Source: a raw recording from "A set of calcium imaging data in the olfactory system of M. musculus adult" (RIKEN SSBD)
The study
The collection images sensory neuron cell bodies, their axon terminals in olfactory bulb glomeruli, and mitral/tufted cells in living adult mice by two-photon microscopy, to compare activity during nasal airflow and during odors at several dilutions.

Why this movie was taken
It is one trial of many, with an increase in nasal airflow (rates unknown) as the stimulus; another trial in the record uses amyl acetate. It shows olfactory bulb glomeruli; the GCaMP signal is inferred to come from mitral/tufted cell dendrites (variant and genotype not given). Artificial sniffing, one cycle per 0.6 s (inferred). Stimulus times are not recorded; onset at about 43 s is inferred from signal timing in sampled trials of the series. Both panels show the same 509 x 24 µm strip, about 0.66 µm per displayed pixel. Top: fluorescence in gray. Bottom: dF/F against the mean of 36-41 s: black no change, red +30%, yellow +80%, white +150% or more, blue -25%, cyan -50%. There are 264 frames, 0.106 s apart, each the mean of 3 scans, covering 36.0-63.9 s of a 70 s recording. The dF/F is blurred (4 µm); motion and bleaching are not corrected, so shifts or drift can mimic signal changes.

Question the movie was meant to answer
Does glomerular calcium signal change when nasal airflow is increased, and if so where, when and in which direction?

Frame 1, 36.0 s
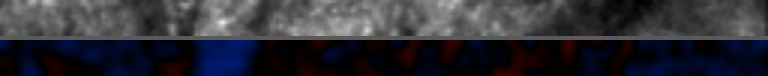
Each olfactory bulb glomerulus is a ball of neuropil where the axons of sensory neurons sharing one odorant receptor converge onto mitral and tufted cell dendrites, with periglomerular and short-axon interneurons adding inhibition. GCaMP, probably in those dendrites, brightens as spikes and synaptic input raise calcium, so each glomerulus reports the output side of one receptor channel. In other work about half of sensory neurons also respond to mechanical force, to degrees that differ with the receptor [PMC12506969]. Stronger flow could therefore excite some glomeruli, while lateral inhibition or reduced drive lowers calcium in others; the coming flow increase tests this.

The bulb is now under baseline artificial sniffing, before the inferred onset. Bright, mottled neuropil is broken by darker gaps, probably borders between glomeruli or vessels, and most of it lies near its 36-41 s mean with only patchy, noise-like deviations. One compact territory, flanked by dark gaps, is the exception: it sits roughly 10% below its own mean across its whole extent, ending sharply at its edges. Such a unit-wide deficit suggests a single glomerulus whose dendrites share calcium that varies during baseline, perhaps with the sniff cycle. One frame cannot separate a rhythm from slow drift, but tissue motion would be less likely to respect these borders.

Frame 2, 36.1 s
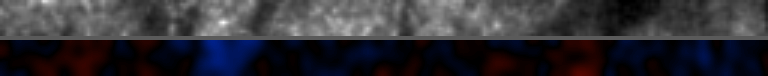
The glomeruli are still at baseline, and the clearest state that carries over is the calcium deficit in the one compact territory. It stays roughly 10% below its own mean across nearly the same extent, while faint deviations elsewhere have rearranged and in places changed sign within 0.1 s. That contrast supports reading the territory as a real unit, probably one glomerulus with shared dendritic calcium. Much of the rest is probably noise from the few photons in each short average. The large territory across one bordering gap may be an exception: its average has moved from about 2% below to about 2% above its mean, too small a step to interpret alone.

The persistence does not yet reveal the cause. The interval is only about a sixth of the inferred sniff cycle, and GCaMP typically takes hundreds of milliseconds to decay, so a trough between sniff-driven inputs would still look low here, as would a slower lull in spontaneous activity. No glomerulus has visibly begun a response.

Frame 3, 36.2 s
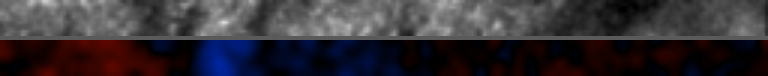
The glomeruli are still at baseline, but their small fluctuations are not independent from spot to spot. Neuropil on one side of the low territory, across a dark gap, has climbed together to about 6% above its mean, up to 10% in places. The compact territory itself remains about 10% below, and the neuropil on its other side has dipped about 3%. Dendrites in one glomerulus share sensory input and are electrically coupled, so such pooled changes could be real. Different receptor channels may be at different phases of the sniff cycle, one receiving input while its neighbour is still in a trough.

The rise continues the small shift of this territory in the preceding average, which makes chance less likely. It is still small, and movement in depth cannot be judged; the neuropil has shifted sideways by well under a micrometre. Return at about 0.6 s intervals would favour sniff coupling. It precedes the inferred flow increase, so it is not evidence of a response to it.

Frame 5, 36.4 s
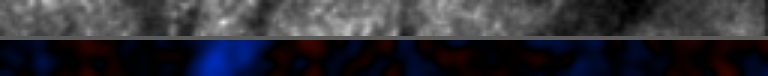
The glomeruli remain at baseline. The neuropil that had risen together by about 6% loses that rise over roughly 0.2 s, weakening to about 4% and then breaking into patches around its mean. Because the rise built up and faded in steps, a chance single-frame fluctuation is less likely. A brief burst of shared input, perhaps from one sniff, could leave such a small transient as calcium is cleared from the dendrites, although the fall is fast for many GCaMP variants and slight tissue movement in depth remains possible. The neuropil on the other side of the low territory does the reverse: its 3% dip has dissolved and it is back at its mean.

The compact territory has not followed either: it is about 12% below its mean after some 0.4 s, or two-thirds of the inferred sniff cycle. A brief trough between sniffs now fits less well, and a slower lull in this glomerulus, or drift, fits better. A full cycle without recovery would strengthen that view.

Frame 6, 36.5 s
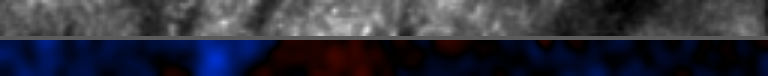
The two large glomerular neighbours keep changing in opposite directions at baseline. Neuropil bordering the low territory on one side has risen from 3% below its mean to 3% above over about 0.2 s. Neuropil beyond the gap on the other side has meanwhile fallen from about 4% above its mean to 6% below. The changes are gradual and cover glomerulus-sized stretches, and sideways tissue shift stays well under a micrometre. Channels receiving sniff-driven input at different phases therefore fit better than sideways movement, though movement in depth could still contribute. The changes are no larger than earlier baseline flicker.

The compact territory remains low after about 0.5 s, averaging about 13% below its mean, which still favours a slow lull or drift over a brief trough. Its deficit is less even, up to about 18% and deepest toward the gap beyond which the neuropil has fallen, with some spill into that gap. The deficit therefore does not mark the glomerular border as sharply as the first frame suggested, and a small contribution from the neighbour's own decline cannot be separated.

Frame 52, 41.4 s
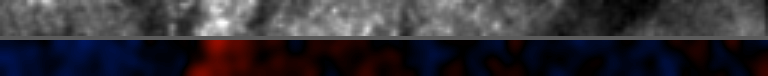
The compact territory is active in irregular bursts before any flow increase. Its lull deepens to about 16% below its mean at 37.3 s, then calcium jumps to about 16% above within roughly 0.7 s. A second burst reaches 23% above at 39.2 s, each decays over half a second or more, and smaller rises follow, the latest to about 10% at 41.4 s. The bursts follow no fixed sniff interval and its neuropil keeps its position, so spontaneous or network-driven activity shared across one glomerulus fits better than drift or sideways movement.

Its two large neighbours behave differently: both pulse steadily every 0.6 s, the inferred sniff period. The territory across the sharper gap swings about 5% either side of its mean, and the central neuropil about 3% in nearly exact opposition. The small early rises and dips were therefore part of a baseline rhythm. In other work, tufted and mitral cells lock to sniffing without odor, at different phases [PMC7378796], so sniff-timed input could drive this, though sniff-locked movement in depth is not excluded. A response to flow must stand out from both kinds of baseline activity.

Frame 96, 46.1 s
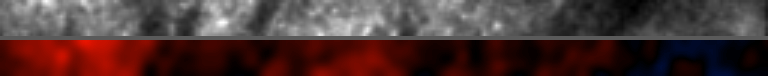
A sudden stimulus drives several glomeruli at once, probably the flow increase. Between 43.2 and 43.4 s calcium in the territory across the sharper gap leaps from near its mean to about +41%, peaking near +44% at 43.5 s. The dim stretch and the far end rise with it to over +20%, but the far end is back below +5% within about 1.6 s. The central neuropil reaches +19% at 43.8 s, on its own sniff phase, while the neuropil just beyond it gains only about 5%, so the response is selective. The compact unit rises to about +23% at the same moment and +28% at 44.6 s, barely above its spontaneous bursts, so its share is uncertain.

By 46 s the territory still pulses between about +9% and +27%, in opposition to the central neuropil's +3% to +13%: a raised level now carries the baseline sniff rhythm. Stronger flow probably drives mechanosensitive sensory neurons. Residual odor is possible, but in another trial of this field amyl acetate strongly drives the compact unit and far end and not this territory, so that odor explains the territory poorly. Neuropil shifts sideways by well under a micrometre; movement in depth is unmeasured.

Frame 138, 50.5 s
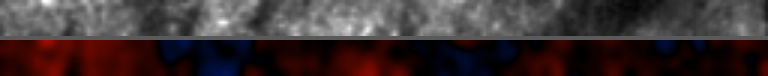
The raised calcium level has partly relaxed, while opposed cycling between glomeruli persists. In the territory beyond the sharper gap, sniff peaks fall from about +24% to +20% and troughs from about +11% to +4-5%, so the average declines while each pulse stays at least as large. In the latest cycle it falls from +20% to +5% within 0.3 s and begins to recover. The central neuropil runs opposite, rising from about +2% to +11% as that territory falls. The repeated cycles strengthen the case for sniff-timed input at different phases, and the neuropil farther along stays near baseline.

The compact unit keeps its irregular swings, dipping to -7% at 47.5 s, reaching +18% at 48.3 s, and now dropping from about +17% to -3%. That is within its pre-stimulus range, so it cannot be credited to flow, and its match with the neighbouring fall need not reflect the sniff. Adaptation of sensory neurons, growing inhibition or a drop in flow could each lower the average while sparing the rhythm. Sideways movement stays small, but sniff-linked movement in depth remains possible.

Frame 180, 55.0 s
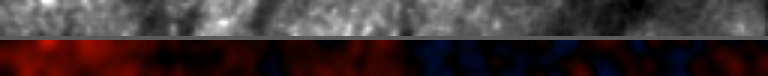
The glomeruli still cycle in opposition about 12 s after the inferred flow increase, so rhythmic input persists rather than fading away. Since 50.5 s the territory beyond the sharper gap has held a nearly steady average of about +9%, with peaks of 13-19% and troughs near baseline. In the latest cycle it climbs from +1% to about +15% within 0.3 s, while the central neuropil declines from about +13% to +2%. Rises and falls take similar times. Sniff-timed bursts smoothed by the indicator could give this shape, but a nearly symmetric swing does not distinguish calcium clearance from sniff-linked movement in depth.

The compact unit reaches about +25% at 53.5 s, close to its pre-stimulus high, and in this last half second decays from about +17% to +3%. Its decline parallels the central neuropil, not the other neighbour as at 50.5 s, as expected of irregular activity not tied to one sniff phase; flow remains unproven as its cause. Neuropil farther along averages only about 2% above baseline and ends near it, keeping the response selective, though weak inhibition and bleaching are indistinguishable there.

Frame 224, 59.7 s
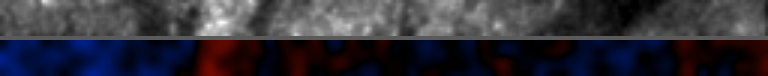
The territory beyond the sharper gap has lost its raised calcium level and now sits below baseline. Its last large sniff pulse reaches about +15% at 54.9 s; it stays near zero through 55.5 s, is 8% down by 55.9 s and about 13% down at 58.1 s. Weak pulses persist, here between about 12% and 7% below baseline, so sniff-timed input probably continues. In another trial of this field an amyl acetate response also ends between 55.1 and 56.0 s. The flow increase therefore probably ended on the same schedule, leaving adapted sensory neurons or lingering inhibition, although stimulus times are unrecorded.

The central neuropil keeps its pulse, rising from near baseline to about +8% and falling again, with its peak near the other territory's trough. The compact unit swings from +14% at 56.4 s to -15% at 57.7 s and is now near +8%, within its pre-stimulus range.

Uniform bleaching would not spare these neighbours. However, the deficit spills into the adjoining dim gap, and the dim stretch before the far end is also about 4% low, so a local focal shift or background loss may contribute.

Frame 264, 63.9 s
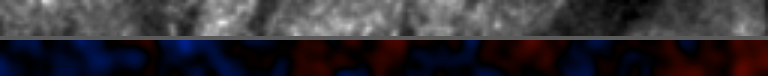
The territory beyond the sharper gap still receives pulsed input, but around a lowered calcium level that has not steadily recovered. Since 59.7 s it has moved between about 2% and 13% below baseline; in the last cycle it sinks to 13% below, then recovers to about 3% below within roughly 0.3 s. The central neuropil peaks near +9% just before that trough and fades toward +2% as its neighbour recovers, keeping the opposed rhythm of the baseline.

The reversal from elevation to deficit fits the end of stronger flow followed by adaptation or inhibition, although the flow's end is unrecorded and focal drift remains possible. The compact unit bursts to about +26% near 60.4 s, long after the territory's response has ended, which again shows large swings without raised flow being evident. It now slips from slightly above baseline to just below it.

Across the movie, the clearest candidate flow response is this territory's abrupt rise and later undershoot, joined at onset by brief rises in the far end and dim stretch and a weaker rise in the central neuropil. The central level stays mildly raised after the reversal, so part of it may be slow drift. One trial cannot establish that flow caused these changes, or fully separate flow from residual odor.

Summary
Each glomerulus pools sensory neurons sharing one odorant receptor and passes their input to mitral and tufted cell dendrites, the inferred source of the GCaMP signal. From 36 to 43 s, the territory beyond the sharper gap pulsed about 5% either side of its mean every 0.60 s, probably with each artificial sniff, and the central neuropil about 3% in opposition. The compact unit fired irregular bursts between -16% and +23%. Between 43.2 and 43.4 s the territory jumped to about +41%, peaking near +44% at 43.5 s. The dim stretch and far end rose over 20% with it, the far end decaying below +5% within about 1.6 s, and the central neuropil reached +19%. The territory's average fell to about +9% by 51 s and then held, with pulses still reaching +15% at 54.9 s. Between 55 and 56 s it dropped below baseline and stayed about 2-13% low to the end, still pulsing weakly.

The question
Mostly. Calcium rose abruptly at about 43.3 s in the territory beyond the sharper gap, stayed above baseline on average until about 55 s, then reversed. The far end and dim stretch rose briefly, the central neuropil rose less, and the neuropil between them gained about 5%. The central level stayed about 5% up after the reversal, so part of it may be drift; the compact unit rose at onset but barely beyond its spontaneous range. In the amyl acetate trial of the same field, the response starts at the same time and ends between 55.1 and 56.0 s, so a stimulus lasting about 12 s is likely and suppression during continued flow less so. There the compact unit rises above 100% and the far end above 80%, while this territory dips slightly. Leftover amyl acetate therefore explains the territory poorly, though it could contribute to the far end; other odors are not excluded. Sideways tissue shift stays below about a micrometre, but movement in depth was not measured. Stimulus times are unrecorded, and one trial cannot prove that flow was the cause.

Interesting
1. The sustained level and the pulses separate. By 50-55 s, the territory's troughs return to baseline while peaks reach 13-20%, and the pulse is still larger than before onset. Sensory neurons may adapt tonically yet still respond to each sniff, or inhibition may build up between sniffs. The pattern is fairly certain, the cause is not. Imaging sensory axon terminals under the same flow step would tell input adaptation from bulb inhibition.

2. After about 55.5 s the territory stays below baseline for over 8 s without steady recovery, while its mean in the amyl acetate trial ends near baseline. This could be an off-response from adapted input or lasting inhibition. Confidence is moderate, because focal drift could contribute; bleaching alone fits poorly, as neighbours are spared. Repeated trials with varied durations, motion correction and a calcium-independent marker would test it.

3. The territory and central neuropil pulse in near-exact opposition before, during and after the response, and also in the amyl acetate trial, so stronger flow did not create the opposition; it enlarged the territory's pulse. In other work, tufted and mitral cells lock to sniffing at different phases without odor [PMC7378796], so cell mix, receptor channel or inhibition could set the phase. Confidence in the opposition is high, in its cause low, since sniff-linked movement in depth could add to it. Recording the sniff signal, changing its period, blocking GABA receptors locally and imaging a calcium-independent marker would discriminate.

